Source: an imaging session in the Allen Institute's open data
# Slow cells with busy and silent spells: why one motor cortex neuron failed a mouse and another did not

A mouse was given two neurons in its own motor cortex, one after the other, with which to pull a water spout towards its mouth. With the first it earned 2 rewards in 14 trials. With the second it earned 32 in 35. That looks like learning, and the session notes call the second cell "a learner".

The cells suggest a different account. The labelled neurons in this patch of cortex produce large calcium bursts that take many seconds to fade, and some of them switch between busy and silent spells lasting minutes. The first chosen cell fell silent just as its block began. The second had become busy, along with several others, before its turn came. Beneath these slow changes the population does follow the task. A shared wave of activity opens most trials, and a few cells burst at their own preferred times over the four seconds after a reward.

## The cells and the task

The upper layers of motor cortex combine input from sensory cortex, the thalamus and the arousal systems, and pass the result to the deeper neurons that influence movement. A brain–computer interface makes one of these cells directly responsible for an outcome, so that one can ask how the brain finds and drives it.

Each trial began with the spout withdrawing and a tone sounding. Whenever the chosen cell's fluorescence exceeded a threshold, set near its median at rest, the spout stepped closer, with a delay of about 0.4 s. If it arrived within 10 s, a lick released water. After a reward, the next trial began two seconds after the cell had dipped below threshold. In other mice trained on this task, success improves over tens of trials and the chosen cell increases its activity more than its neighbours do (Daie and colleagues, 2026, preprint).

This mouse was a four-month-old wild-type male, imaged 118 µm below the surface of primary motor cortex, eleven weeks after an injection. The recording covers 77 s of rest, a first block of 170 s and a second block of 387 s, which a software fault cut short. Population figures refer to 57 clearly active cell bodies in the second block. Only 22 spots, including both chosen cells, could be followed through the first block.

The records do not say what was injected, so the cell type and the indicator are unknown. I take the signal to be calcium. The cells lie in two bright patches about 500 µm apart, with a thin scatter between and around them. Many are round or spindle-shaped, with fine processes running sideways. My guess is that they are virally labelled interneurons, but nothing here proves it. "Burst" below means a large, abrupt rise in fluorescence; spikes were not recorded.

## 1. Cell bodies hold on to each burst for many seconds

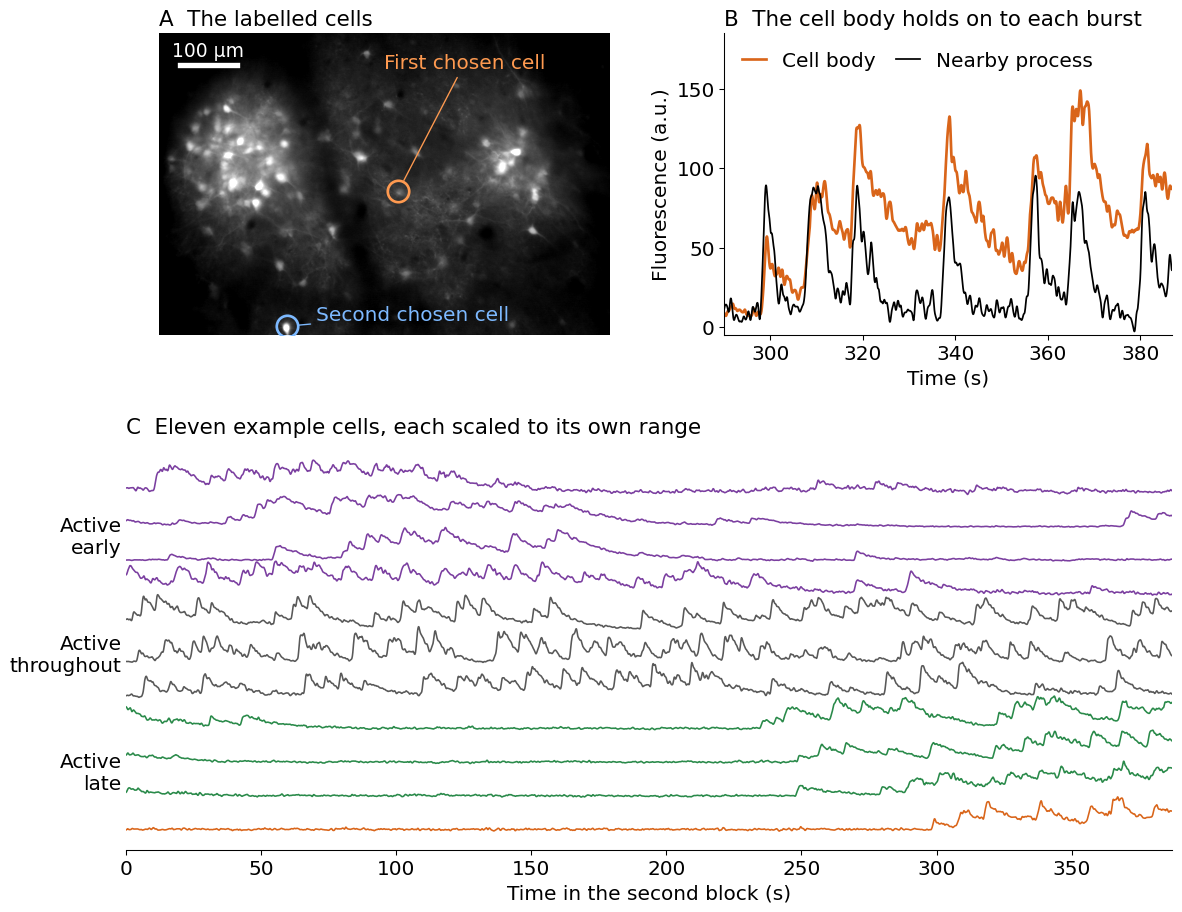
The 57 cells produced 856 bursts, a median of 2.0 per cell per minute. A typical burst rose in 0.7 s and added about 160% of the cell's resting fluorescence. It fell halfway back to its starting level in 3 to 4 s, then trailed towards rest with a time constant of about 12 s (8 to 19 s for the middle half of cells). Common calcium indicators ordinarily recover within a second or two. Here the median gap between bursts was 13 s, so one burst often built on the remains of the last.

One cell hints at where the slowness arises (panel B). A thin process 37 µm from the first chosen cell, presumably its dendrite, shared all seven of that cell's bursts. The process recovered with a time constant of about 3 s and returned to baseline between them. The cell body took about 12 s and climbed like a staircase. In this cell, at least, the long tail is unlikely to be continued firing, which should have kept the dendrite bright as well.

The likely cause is slow clearance from a large compartment loaded with indicator, which itself binds calcium. Cells in the two bright patches had tails of about 15 s, against 8 s for the scattered cells, although within either group brighter cells were not reliably slower. The cell bodies also lack the dark nucleus usually seen with such indicators. Other work shows that virally expressed indicator accumulates in nuclei by 8 to 13 weeks and that such cells behave abnormally (Geng and colleagues, 2022). The long tails may therefore belong to the labelling more than to the natural cell. They still mattered to the mouse, because fluorescence was what moved the spout.

## 2. Cells switch on and off over minutes, sometimes together

Between the first and last thirds of the second block, 12 cells more than doubled their average signal and 9 lost more than half of it (panel C above). The population produced between 131 and 156 bursts in every sixth of the block. That is no steadier than a sum of independent cells would be, so nothing suggests that one cell makes up for another.

Rare bursts leave long gaps by chance, and chance explains many of the silences, but not all. Among 50 cells with at least six bursts, 22 had a gap longer than 100 s, where random timing predicts 15. Seven had gaps too long for their own burst rate, where two or three would be expected, and these lasted 140 to 299 s.

The switches were partly coordinated. Four cells up to 280 µm apart resumed bursting within 22 s of one another, about four minutes into the block. Across the population, one slow pattern accounted for 35% of the slow variation, against 26% when the cells' time courses were shifted independently.

Another shared switch came midway through the first block, when no rewards were arriving. Between its first 90 s and its last 80 s, 7 of the 22 monitored spots more than doubled their signal and none halved. The 20 unchosen spots brightened by 36% overall.

A drifting focus is an unlikely cause, because silent cells kept a steady baseline and came back with abrupt bursts. Two of the four returning cells had also been busy in the first block, so they went on, off and on again. My guess is that a slowly changing neuromodulatory state carries different cells across their burst thresholds. Altered excitability from heavy labelling is a real alternative.

## 3. Success followed each chosen cell's busy and silent spells

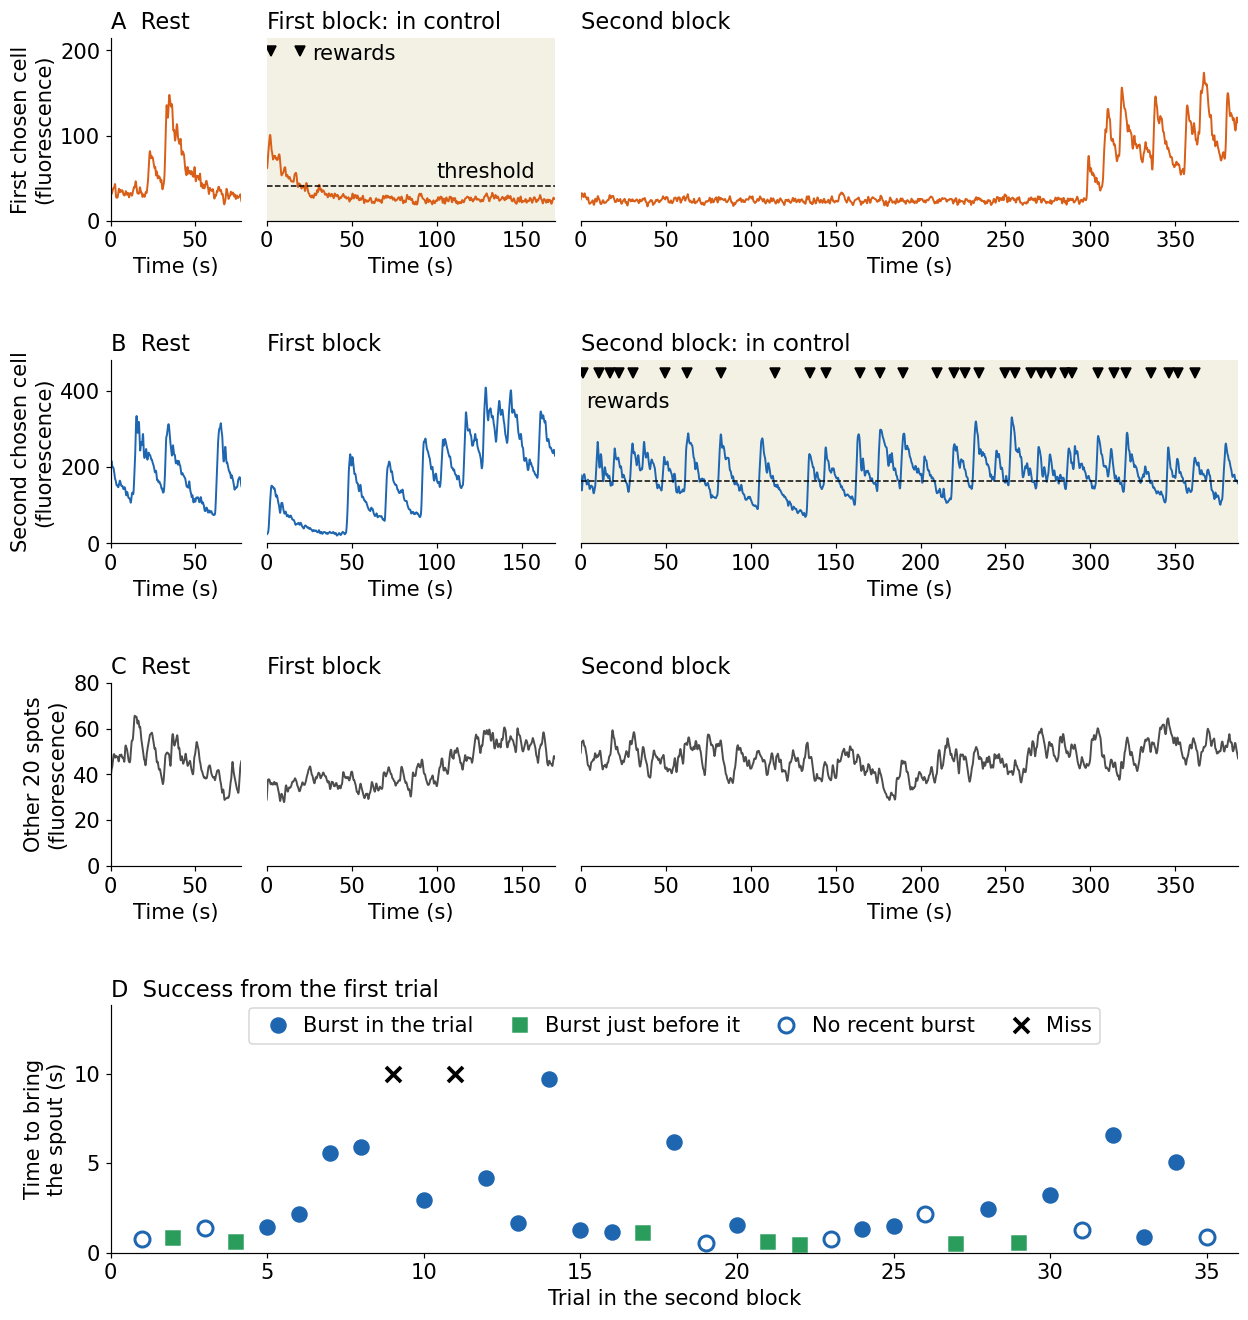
The first chosen cell had been active at rest, and it burst in the opening second of its block. The fading tail of that burst lasted through the first two trials, which were rewarded. The cell then stayed quiet, and the mouse missed twelve trials in a row. No further burst was seen for more than eight minutes, of which 53 s between blocks went unrecorded. Then, when it no longer controlled anything, the cell burst seven times in 82 s.

The second chosen cell succeeded on its first eight trials and brought the spout within reach on 33 of 35. It took a median of 1.9 s over the first ten trials and 1.8 s over the last ten, with no trend across the block (p = 0.5). Its change in activity between the two halves ranked 29th of 57 cells.

Some evidence does point towards learning. Both misses came in the first eleven trials. The cell's burst rate rose from 2.3 per minute at rest (only three bursts), to 3.5 in the first block, to 4.5 when it was in control. Passed through the same spout rule, its activity at rest would have won about 72% of trials and its first-block activity about 49%, compared with 92% for its own block.

But the increase came too early, as part of the shared switch in the first block (panel C). In the last 80 s of that block, with no control over the spout and no rewards arriving, this cell burst seven times, or 5.3 per minute. It spent 90% of that time above its future threshold, compared with 63% once it was in control. Reward may have kept the cell busy, but reward did not make it busy.

Its slow decay helped too. On 14 of the 33 successful trials no new burst was detected between trial start and the spout's arrival (panel D). On seven of these the cell had burst in the two-second pause before the trial and was still bright. On the other seven, an older tail and small rises were enough. The 14 were the fastest trials, at a median of 0.8 s against 2.5 s. Brightness just before a trial strongly predicted how soon it would be won (rank correlation −0.75 with time taken). Such a signal may be a blurred teacher, because about one success in five followed no recent burst.

## 4. A shared wave opens the trial

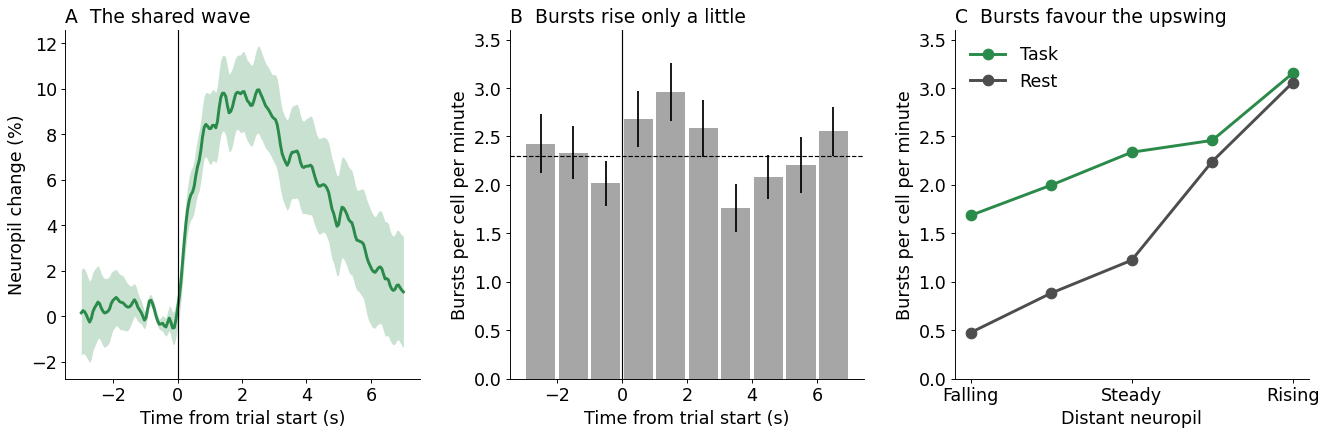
The neuropil, the mesh of labelled processes and out-of-focus cells around the cell bodies, behaved quite differently from any single cell. It swelled and subsided over several seconds across the whole field. The two bright patches moved together (correlation 0.66) despite the half millimetre between them.

At trial start the neuropil brightened by 8.5% on average, rising on 28 of 34 trials (p < 0.001 against shifted timing). It reached half its peak in about 0.3 s and subsided over about seven seconds. The response did not grow or shrink with practice. It was still 6% on trials in which the spout came late or never, so it did not depend on success.

The tone alone seems insufficient. In the first block, after misses, the tone still sounded but the spout had little distance to withdraw. The monitored spots then brightened by only 0.5%, against 7.6% in the second block (p = 0.02). The retreating spout may be the effective stimulus, or the response may need an engaged animal. Waves also arose at rest, and there they were larger: the neuropil fluctuated by 18% of its mean, against 10% in the task.

The most probable source is a broad input tied to arousal or body movement. The brain did shift slightly at trial start, and discounting what tracked image motion cut the response to 4.6%, which was still reliable. Stray light could account for only about 3% of the response. Without pupil or body measurements, arousal and movement cannot be separated.

## 5. The wave tilts the odds of a burst without synchronising the cells

Bursts became only 25% more frequent just after trial start (p = 0.002). Ten of the 57 cells were reliably locked to trial start, nine of them rising fastest 0.4 to 1.4 s after it. Five of the ten remained once image motion was discounted.

Bursts favoured the wave's upswing whether or not a trial had just begun. When neuropil more than 200 µm away was rising fastest, cells burst 3.2 times per minute. When it was falling fastest they burst 1.7 times. At rest the contrast was sharper, 3.1 against 0.5. The wave's own light leaks into every cell, but the link survived even a generous subtraction of that light.

The second chosen cell was one of these followers. Its bursts coincided with an 8% rise in distant neuropil, and all three of its bursts at rest came on large upswings. Of 27 bursts during the task, 10 came in the two seconds after trial start, where its own spacing predicts 6 (p = 0.04). The trial's opening wave may thus have helped to trigger the very cell that won the trial.

Even so, the cells mostly acted alone. The typical pair's second-to-second correlation was 0.02. No more than 10 of the 57 ever burst within the same second, which is about what chance gives. Coincident bursts exceeded chance by 58% for neighbours within 40 µm, by 25% at 40 to 100 µm and by 1% beyond 250 µm. Some of the closest pairs probably share light. The overall picture fits a weak common drive acting on cells with high thresholds, each of which bursts only when its own inputs and state also allow.

## 6. A few cells burst at their own times after the reward

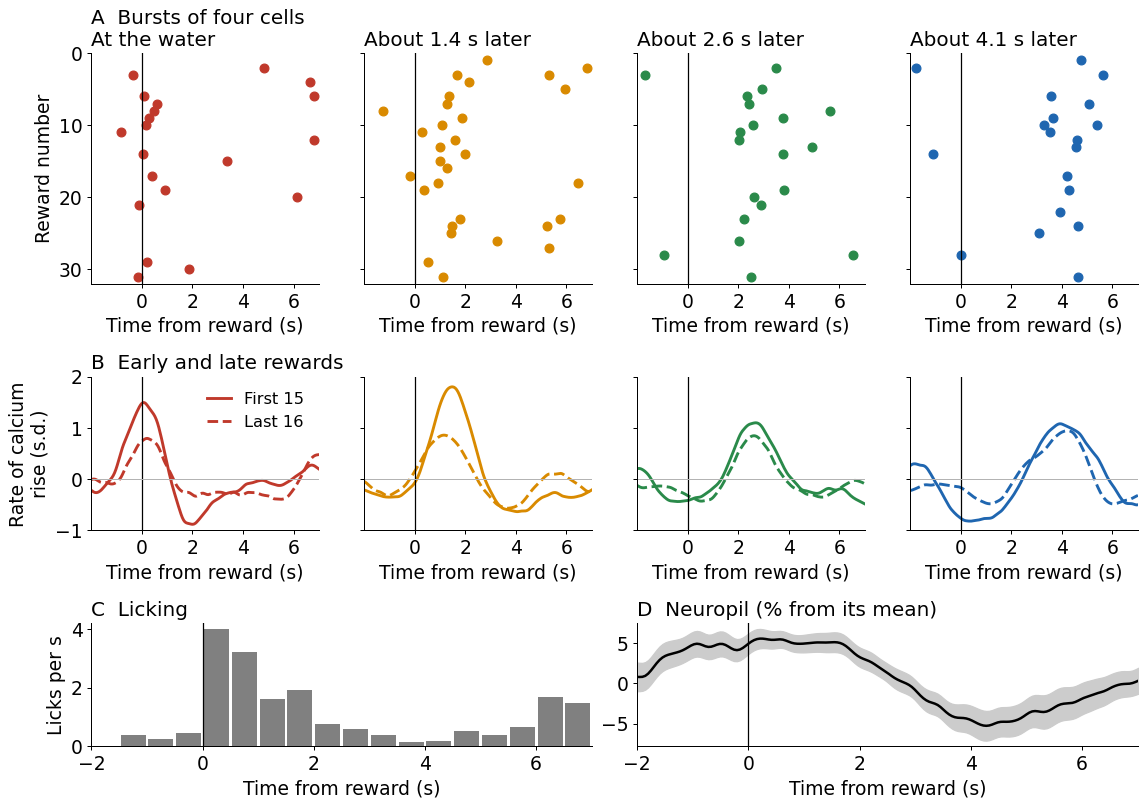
Sixteen cells, including the one in control, had activity reliably timed to reward. Setting the controlling cell aside, the four strongest rose fastest at 0.1, 1.4, 2.6 and 4.1 s after the water. Each kept its time to within 0.4 s between the first and second halves of the block, though the two earliest responses weakened by a third to a half. Each burst within a second of its preferred time on 12 to 17 of 31 rewards, about three times as often as evenly spread bursts would. Only four rewards drew the full sequence. The cells lay 190 to 560 µm apart, so this was no local ripple.

The timing is not just a product of picking good examples. The most strongly modulated cells, chosen on half of the rewards, kept their peak times on the other half to within a median of 0.8 s, against 2.7 s by chance. Their overall rank order was only weakly preserved (correlation 0.2), so a clean sequence belongs to a handful of cells. Discounting image motion left at most half of the reward-timed cells reliable, so movement may drive many of them. The four strongest were among those left, and they kept their times when the next trial was more than 6 s away.

They do not all mark the same event. On ten trials the mouse waited over a second before licking the spout that had arrived. The earliest cell then followed the rewarded lick, whereas the 1.4 s cell followed the spout's arrival. Bouts of licking without water drew about a third of the usual response from the earliest cell and none from the other three.

Some cells paused, among them the 4.1 s cell. The five most suppressed, chosen on half of the rewards, burst at about a third of their average rate in the 2.5 s after the remaining rewards.

Cortical interneurons containing the peptide VIP are known to respond to reward with fast, delayed and sustained time courses, and to be modulated by arousal (Szadai and colleagues, 2022). That is a resemblance and does not identify these cells. The order here need not be a chain in which one cell excites the next. Each cell could follow a different stage of approaching, drinking and settling down.

## 7. One cell runs clearly against the wave, and many show no tie to the task

The 4.1 s cell is the most unusual in the field. It bursts when licking has nearly stopped and the neuropil is at its lowest, 4.3 s after reward. It showed the same preference in its four bursts at rest, with no water on offer. Its calcium rose when the neuropil was low, with a correlation of about −0.3 both in the task and at rest. Both values were the most negative among the 30 cells active enough to compare, though a few others leaned the same way.

Across those 30 cells, the preference for a high or low wave carried over from rest to task (rank correlation 0.69, and 0.63 to 0.71 however the neuropil light was subtracted). Part of the reward sequence may therefore come from standing relationships between each cell and the shared wave, which the task merely sets in motion. A plausible guess for the late cell is that it is inhibited while the wave is high and bursts on release.

Twenty-three cells were reliably tied to trial start or reward, and twelve more were borderline. The remaining 22 showed no sign of following either. Many of those burst too rarely for a preference to show, with a median of 9 bursts against 23 in the task-related cells. Five, however, burst 17 to 28 times and still followed neither event.

## What this session adds

In this one mouse, over about eleven minutes of recording, three influences shaped these cells' activity. In some cells, spells lasting minutes set whether they burst at all. A shared wave lasting seconds shifted the chance of bursting. For a minority, the events around reward set the moment. The slowest influence best explains why the mouse failed with one neuron and succeeded with another. The session is too short to rule out learning, but it shows that a cell can double its activity, or fall silent for minutes, without being rewarded for either.

